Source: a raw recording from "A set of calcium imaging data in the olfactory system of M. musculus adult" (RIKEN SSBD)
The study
Two-photon GCaMP imaging of the living adult mouse olfactory system, from sensory neuron cell bodies and their axon terminals to mitral/tufted cell dendrites and cell bodies, comparing activity during nasal airflow and during odors at several dilutions.

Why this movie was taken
It is one full-field recording of a series with odors. The mouse is tracheotomized and artificially sniffed, one cycle per 0.6 s (inferred). GCaMP3 (brighter when calcium rises) is in mitral/tufted cells, here probably their dendrites in glomeruli (inferred). Odor: ethyl hexanoate 1:100 (from the file name). Stimulus times are not recorded; onset at about 55 s is inferred, offset unknown. Both panels show the same 509 x 509 µm field. Left: fluorescence, gray. Right: dF/F against the mean of 48-53 s; black no change, red to yellow to white increase, blue to cyan decrease. Frames are 0.429 s apart, 39.9-77.3 s of an 81 s recording, 3-frame running mean. No motion or bleaching correction; single sniffs are not resolved, and fast flicker or banding may be aliasing.

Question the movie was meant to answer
Does mitral/tufted cell calcium change around the odor period, and if so where, when and in which direction?

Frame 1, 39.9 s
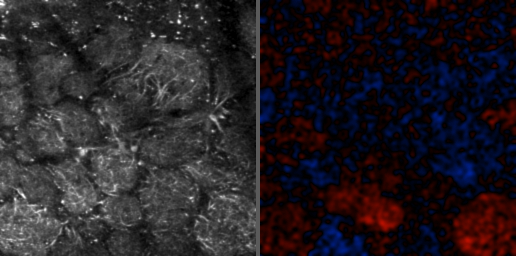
Mitral and tufted cells, the output neurons of the olfactory bulb, probably fill this field with the dendritic tufts they send into glomeruli. GCaMP3 in these cells outlines rounded, closely packed glomeruli threaded with fine branches; a few bright bodies between them, with processes fanning out, could be superficial tufted cells. From other work, each glomerulus collects axons of sensory neurons expressing one odorant receptor, which release glutamate onto the tufts, while periglomerular and short-axon cells inhibit within and between glomeruli. Dendritic calcium therefore reflects excitation minus inhibition and can rise or fall. Ethyl hexanoate, a fruity ester, should engage only receptors that bind it, so the experiment asks which glomeruli change, and in which direction.

The inferred odor onset is still some 15 s away, yet the tufts are not uniformly at their later baseline. Two neighbouring glomeruli and a large one to their side sit above their 48-53 s level, while other patches sit slightly below. Because several differences follow glomerular outlines and have opposite signs, uniform bleaching cannot explain them; probably these glomeruli have ongoing activity, spontaneous or driven by airflow through the nose, which sensory neurons can sense mechanically. Slow focus drift remains possible, and one frame cannot show whether the activity fluctuates.

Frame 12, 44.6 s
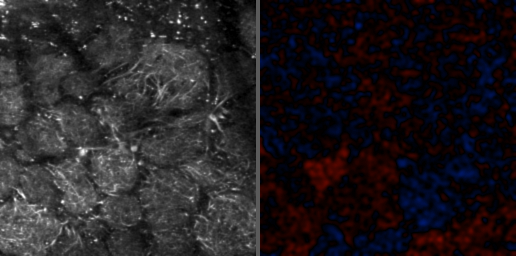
The mitral/tufted tufts fluctuate before the inferred odor onset, and part of this probably follows the artificial sniff. The two neighbouring glomeruli that began above baseline lose nearly all of that excess within about 1 s. The large one to their side falls, recovers to about half and falls again, cresting roughly every 1.5 s, the rhythm a 0.6 s sniff would show when sampled every 0.43 s. A wedge of neuropil beside a bright, probably tufted, cell body follows a slower course of its own, rising to about 10% by 42.5 s and staying raised through 44.6 s. The adjoining central glomerulus dips at 41.6 s and ends slightly high, while its larger neighbour ends slightly low, with a sharp border between them.

These brief, reversing changes make the slow drift I left open a poor explanation. Olfactory sensory neurons respond to air pressure as well as to odor [PMC8007577], so each sniff could excite some glomeruli even in clean air. Dendrites sharing a glomerulus receive common sensory input and are coupled, in other work through gap junctions and glutamate spillover, so their calcium probably moves together. The wedge needs a separate, perhaps spontaneous, drive. An odor response must exceed this restless background.

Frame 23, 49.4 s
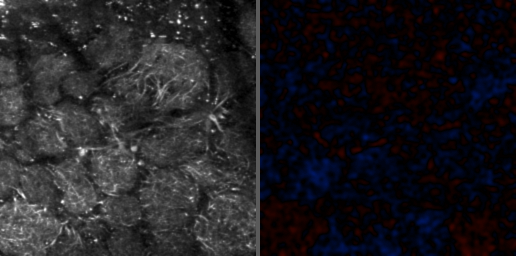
The mitral/tufted tufts keep fluctuating around baseline, with no odor response yet. The two large flanking glomeruli low in the field crest together at 45.9 s, near 47.2 s and at 48.9 s, again about 1.5 s apart, which fits shared sniff-driven input. At 47.2 s the raised wedge of neuropil, which had nearly lost its excess, and the central glomerulus join them before both end slightly low. Other tufts keep their own timing: the larger neighbour of the central glomerulus stays low through 45.9 s and then drifts back, the small glomerulus below the central one rises at 45.5 s and fades within about a second, and a glomerulus at the lower edge stays raised from 46.8 to 48.5 s. A common airflow signal therefore probably adds to activity that each glomerulus generates locally.

At 48.5 s a small round cell body beside the central glomerulus brightens by about 14% along with its thin process, and is nearly back by 49.4 s. Because the indicator is in mitral/tufted cells, it is probably a small tufted cell firing a brief burst, but slight tissue movement could mimic this, since nearby fibres also change.

The flatter map at the end partly reflects entry into the 48-53 s reference period, so it need not mean the network has quietened.

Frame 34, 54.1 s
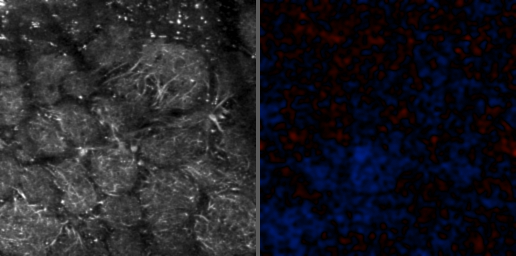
The mitral/tufted tufts are still in their restless pre-odor state, swinging by a few percent, and the two large flanking glomeruli again move together. They are slightly raised at 49.4 s and low at 51.1 s, when the central glomerulus is low too. At 51.9 s most of the lower glomeruli, including the central one, rise together, then return close to baseline within half a second. By 54.1 s the central glomerulus, its neighbours and one of the large flanking glomeruli are low, but this dip, about 6%, is barely deeper than the one at 51.1 s, so it is not evidence of odor-evoked inhibition. Dim neuropil beside the thick-branched glomerulus rises on its own, to about 7% at 50.6 s, and fades by 51.5 s.

The shared swings fit sniff-driven input: the flanking, central and small lower glomeruli have cycled about every 1.5 s since the start, the apparent rhythm of a 0.6 s sniff at this frame rate. The frame averaging hides most of each true sniff, so the real modulation is probably larger. The large glomerulus with thick, branching dendrites stays nearly flat, as do the elongated glomerulus beside the central one and its upper neighbours, so this drive is glomerulus-specific. Movement of the whole tissue would not spare them so neatly.

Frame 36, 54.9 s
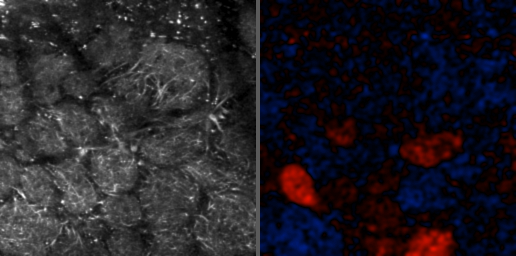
Ethyl hexanoate has probably reached the sensory epithelium, and a subset of mitral/tufted tufts is now being driven. At 54.5 s the tufts were still near baseline or slightly low. By 54.9 s an oval glomerulus beside the large lower flanking one and another at the lower edge of the field rise by almost 20%, beyond any earlier fluctuation. An elongated glomerulus beside the central one and part of a smaller glomerulus on the central one's other side rise by 4-10%, small but well outside their own quiet baselines. Each increase stops at its glomerulus's border, as expected if sensory axons carrying ester-binding receptors release glutamate onto the tufts they share.

The oval and lower-edge glomeruli also lead in two further trials of this odor, ahead of the central glomerulus between them, so their early start is probably real. Glomeruli in the upper field cannot be called late, because the laser probably scans each frame downward and reaches them before the odor's effect begins; frame averaging blurs the onset as well.

The central glomerulus loses its dip, and it and its lower neighbours are faintly raised, still within background. A large glomerulus below the elongated one is about 5% low, no clear departure from its earlier dips, and one flanking glomerulus was already low before this step.

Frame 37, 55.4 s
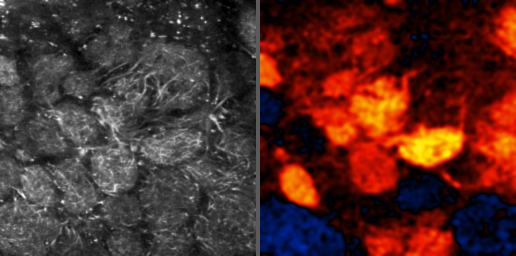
Excitation now appears across much of the field and far exceeds the pre-odor fluctuations. The elongated glomerulus rises most, to about 60-70%, and the oval one strengthens to about 50%, while the early glomerulus at the lower edge grows less as its neighbour joins it. The glomerulus above the central one goes from near baseline to one of the strongest responses, glomeruli at the margins of the field reach about 40%, and the central glomerulus follows more weakly. Odor at 1:100 probably engages receptors of differing affinity, but frame averaging and the line-by-line scan mean that this one-frame delay cannot rank them.

Calcium also rises in thin processes leaving active glomeruli, probably mitral/tufted dendrites carrying excitation beyond the tuft.

One large lower flanking glomerulus is now about 9% low with a sharp border, slightly deeper than any pre-odor dip. Its counterpart and the glomerulus below the elongated one are only 3-4% low, within earlier variation. Inhibition through periglomerular or short-axon cells could lower the tufts, but so could less sensory glutamate: elsewhere, suppressed mitral/tufted tufts nearly always show reduced glutamate input [PMC8059884]. The thick-branched glomerulus changes little, so recruitment remains selective.

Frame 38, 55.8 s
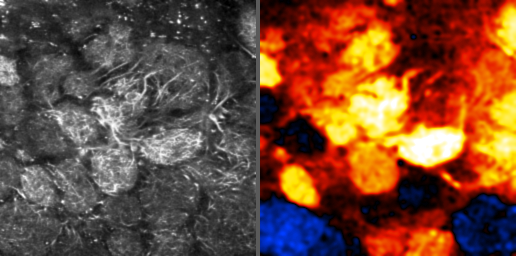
The odor-driven mitral/tufted tufts are still accumulating calcium, about a second after the response began. The elongated glomerulus and the one above the central glomerulus remain strongest, both near 120%, and also brighten in raw fluorescence. A glomerulus higher up in the field, raised only about 20% one frame earlier, jumps to about 75%, and the neuropil on the far side of the elongated glomerulus and the glomeruli at the field's margins rise as strongly or more. The central glomerulus and those at the lower edge rise less. Continued sensory glutamate release, perhaps over successive sniffs, probably adds to slow GCaMP3 decay, so a later rise need not mean weaker receptor binding.

Processes leaving the two strongest glomeruli brighten further, and an oblique one appears across the otherwise weakly raised thick-branched glomerulus, as expected if dendrites carry activity past neighbouring tufts.

One large flanking glomerulus falls to about 18% below baseline, roughly three times its deepest pre-odor dip, so this is now odor-evoked suppression. Because that glomerulus had a sniff-linked rhythm before the odor, lateral inhibition of its tufts and a loss of its ongoing sensory drive are both plausible. Its counterpart and the glomerulus below the elongated one stay within earlier variation, so suppression here is selective.

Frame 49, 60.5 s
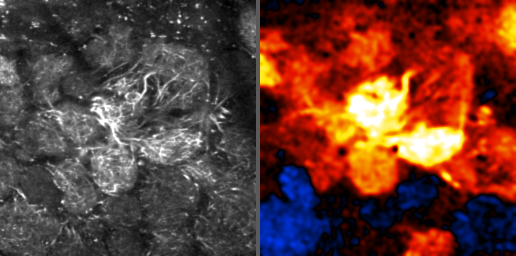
The odor response peaks between 55.8 and 57.1 s, most strongly near 56.7 s, and the mitral/tufted tufts then follow separate time courses. The elongated glomerulus, the one above the central glomerulus and the one higher up all exceed the dF/F display's 150% ceiling, which hides how much they fade; in raw fluorescence the first two lose about a third by 60.5 s yet remain the strongest. The one higher up falls far faster, to about 40%, and the neuropil beyond the elongated one to about 30%, where part of a probably tufted cell and its processes stays raised. Neuropil beside the thick-branched glomerulus surges past 120% and is back at baseline by 60.5 s. The central glomerulus drops from 80% to just above 50% and holds there with a sniff-rate ripple, so each sniff probably still delivers odor.

The early oval glomerulus halves by 56.7 s and lies below baseline from 57.5 s, while the glomerulus above it becomes weakly excited and stays so. Indicator decay alone cannot produce that undershoot; delayed inhibition, or sensory input reduced below its resting level, is needed.

One flanking glomerulus stays 15-20% low for seconds, well beyond its pre-odor dips. Its counterpart is only about 4% low. The dip below the elongated glomerulus deepens to about 8% while that neighbour is near peak, so it too becomes a likely suppression.

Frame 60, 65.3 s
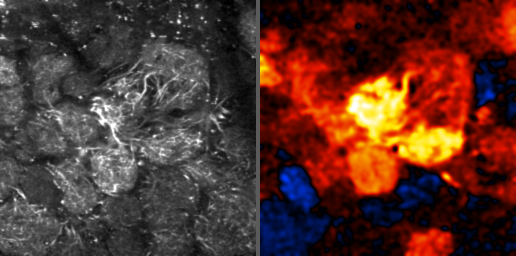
The mitral/tufted tufts are slowly losing odor-evoked calcium rather than switching off together. The elongated glomerulus weakens steadily, by about 40% of its remaining response, twice as much as the one above the central glomerulus, while the central and lower-edge glomeruli nearly hold their plateaus, rippling at the sniff rate. GCaMP3 usually decays within about a second, so sensory or recurrent excitation probably still sustains these tufts. The gradual loss fits sensory adaptation, reduced glutamate release or accumulating inhibition; no abrupt, shared fall marks odor offset.

The glomerulus higher up loses nearly all its residual response by about 63.5 s, yet a thin process there remains visible almost as long, suggesting that one cell or dendrite outlasts the surrounding tuft.

The flanking glomerulus on the elongated one's side has returned to within a few percent of baseline by about 61 s and only ripples from then on. The strongly suppressed one recovers slowly, from about 15% to 7-8% low, while the early oval one stays fully suppressed. Suppression therefore fades at different rates in different glomeruli. The dip just below the weakening elongated glomerulus persists at about 5%. Neuropil beside the thick-branched glomerulus, strongly excited earlier, turns low by 62-63 s; it does the same in two other trials, so drift is an unlikely cause.

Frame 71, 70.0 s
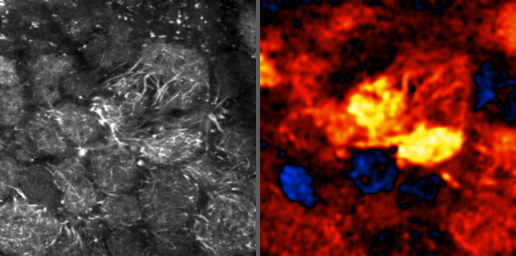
Ethyl hexanoate drive has probably been withdrawn around 67 s, exposing how differently the mitral/tufted tufts depend on it. The central glomerulus holds about 40% until 67.0 s, then collapses and lies below baseline by 68.3 s, staying there; the lower-edge glomerulus also loses its plateau. The undershoot needs active inhibition or loss of ongoing excitation, not just GCaMP3 decay. Two small bodies at the central glomerulus's border brighten by roughly 40% of baseline as its tuft dims. They do so in other trials too, so they are probably tufted cells excited at offset; off-responding juxtaglomerular cells are known from other work [PMC3578271].

The still-suppressed flanking glomerulus jumps back to baseline between 66.6 and 67.4 s and climbs to about 15% above it, while its counterpart reaches about 20%. Both exceed any pre-odor swing, so release from suppression alone may not suffice and rebound is likely. The early oval glomerulus stays low, so its suppression outlasts theirs.

The elongated glomerulus reverses its decline and regains about a quarter of its signal between 67.0 and 69.6 s, while the one above the central glomerulus fades. Two further trials repeat this whole switch within half a second of 67 s, so it is tied to the protocol and very likely to odor offset. Renewed excitation as inhibition lifts, or residual odor, could lift the elongated glomerulus.

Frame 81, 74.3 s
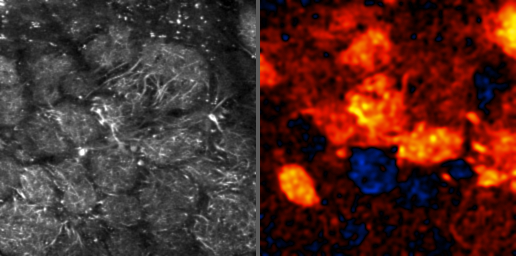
The network is in an off phase, and glomeruli silenced during the odor now switch on. The early oval glomerulus loses its suppression by 71.3 s, is excited at 72.1 s and stays strongly active from 73.0 s, with its dark tuft filling in with raw fluorescence. The glomerulus higher up, which responded and then faded during the odor, reactivates by 73.0 s. Neuropil beyond the elongated glomerulus strengthens modestly, and its probably tufted cell rises steeply between 70 and 73 s.

The same sequence, starting within half a second of 71 s, occurs in two other trials, so it is a programmed consequence of the stimulus, not chance activity. Lasting post-odor activity that inverts the odor pattern is known in mouse mitral/tufted cells, where release from inhibition has been proposed [PMC13066794]. Alternatively, sensitive sensory neurons may enter depolarization block at high concentration, as other work reports, and fire again as odor clears; that would fit the oval glomerulus's early response, abrupt collapse and delay of some 4 s after the presumed offset.

The elongated glomerulus and the one above the central glomerulus now weaken together, consistent with fading residual drive. The central glomerulus stays suppressed. One flanking glomerulus returns close to baseline while its counterpart remains about 10% raised, so recovery is still glomerulus-specific.

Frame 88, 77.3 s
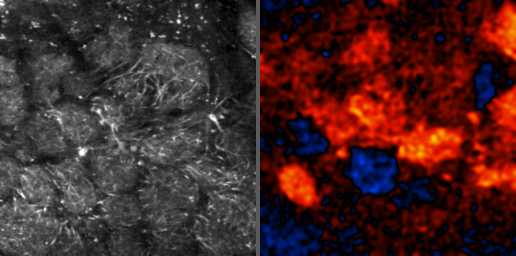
The off phase is running down, as the excited mitral/tufted tufts lose calcium gradually. The reactivated oval glomerulus peaks near 75 s and then weakens alongside the upper and elongated glomeruli and the one above the central glomerulus, and the neuropil beyond the elongated glomerulus fades mainly after 76 s. Clearing of residual odor, with less sensory glutamate release, could explain this, although all remain above baseline. The oval glomerulus's off response lasts at least 6 s, so it is more than a brief rebound burst; sustained sensory drive or prolonged disinhibition fits better.

The central glomerulus stays suppressed about 9 s after its collapse. Its sniff-rate ripple, clear before and during the odor, has nearly vanished since 70 s, so its tufts have probably lost much of their ongoing airflow-linked excitation; inhibition that blocks this input would look the same. The dip below the elongated glomerulus is now slight. The glomerulus just above the oval one turns a few percent low by 77.3 s, and one flanking glomerulus from 76.9 s. Its counterpart, still about 13% raised at 76.0 s, falls almost to baseline by 77.3 s. These late, small shifts resemble pre-odor fluctuations in size. The circuit has not returned to its pre-odor state.

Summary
Mitral/tufted tufts sum glutamate from sensory axons, sorted by receptor into glomeruli, with inhibition from periglomerular and short-axon cells; their calcium probably reports that balance. From 39.9 to 54.5 s several lower glomeruli fluctuated weakly at the apparent rate of the artificial sniff, so airflow probably drives them, while others stayed flat or drifted on their own. At 54.9 s a few glomeruli rose sharply; by 55.8 s excitation was widespread while one large flanking glomerulus fell by about 18%. After a peak near 56.7 s, time courses diverged. The elongated glomerulus and the one above the central glomerulus stayed strongest while fading, the central one settled on a plateau, and the early oval one was below baseline by 57.5 s. Near 67 s, probably odor offset, the central glomerulus collapsed below baseline, the suppressed flanking glomerulus rebounded above it, and the elongated one brightened again. The oval and upper glomeruli switched on by 73.0 s, then faded. At 77.3 s several glomeruli were still excited and the central one suppressed.

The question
Yes: mitral/tufted calcium changes around the inferred odor onset, in both directions. Pre-odor frames (39.9, 54.1 s) show only weak fluctuations. At 55.8 s strong increases fill the elongated, oval, central and upper glomeruli and the one above the central, while one flanking glomerulus decreases clearly; its counterpart's dip of about 4% is within pre-odor variation. By 65.3 s the oval glomerulus has reversed to a decrease; at 77.3 s it is raised and the central one low. Two further trials of the same odor repeat these patterns and times, including the switch near 67 s, so bleaching, drift or chance cannot explain them. The movie answers clearly where and in which direction calcium changed, and when on the recording's clock, but not why: stimulus times are inferred, single sniffs unresolved, and no solvent or odor-free trial was compared.

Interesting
1. The oval glomerulus goes on, off, then on again (54.9, 57.5, 72.1 s), and does so in all three trials. Its sensory axons may enter depolarization block at high concentration, or inhibition may silence the tuft and then lift; in other work the most sensitive glomeruli often respond less as concentration rises, which models explain by inhibition [PMC11908152]. The sequence is clear, the mechanism uncertain. Image sensory terminals and tufts together across dilutions; block would silence the terminals too and vanish at low dose.

2. The central glomerulus drops from plateau to lasting suppression after 67.0 s and loses its sniff-rate ripple. Inhibition may outlast excitation, or ongoing airflow-linked drive may be lost. I am confident of the drop and fairly confident of its link to offset. Record odor timing with a photoionization detector, vary odor duration, and block GABA receptors locally.

3. One flanking glomerulus is suppressed for about 12 s, then rebounds above baseline as the central one collapses. Lateral inhibition is one explanation, but elsewhere suppressed mitral/tufted tufts nearly always show reduced glutamate input [PMC8059884]. Image a glutamate sensor and sensory terminals in this glomerulus, and silence short-axon or periglomerular cells optogenetically.

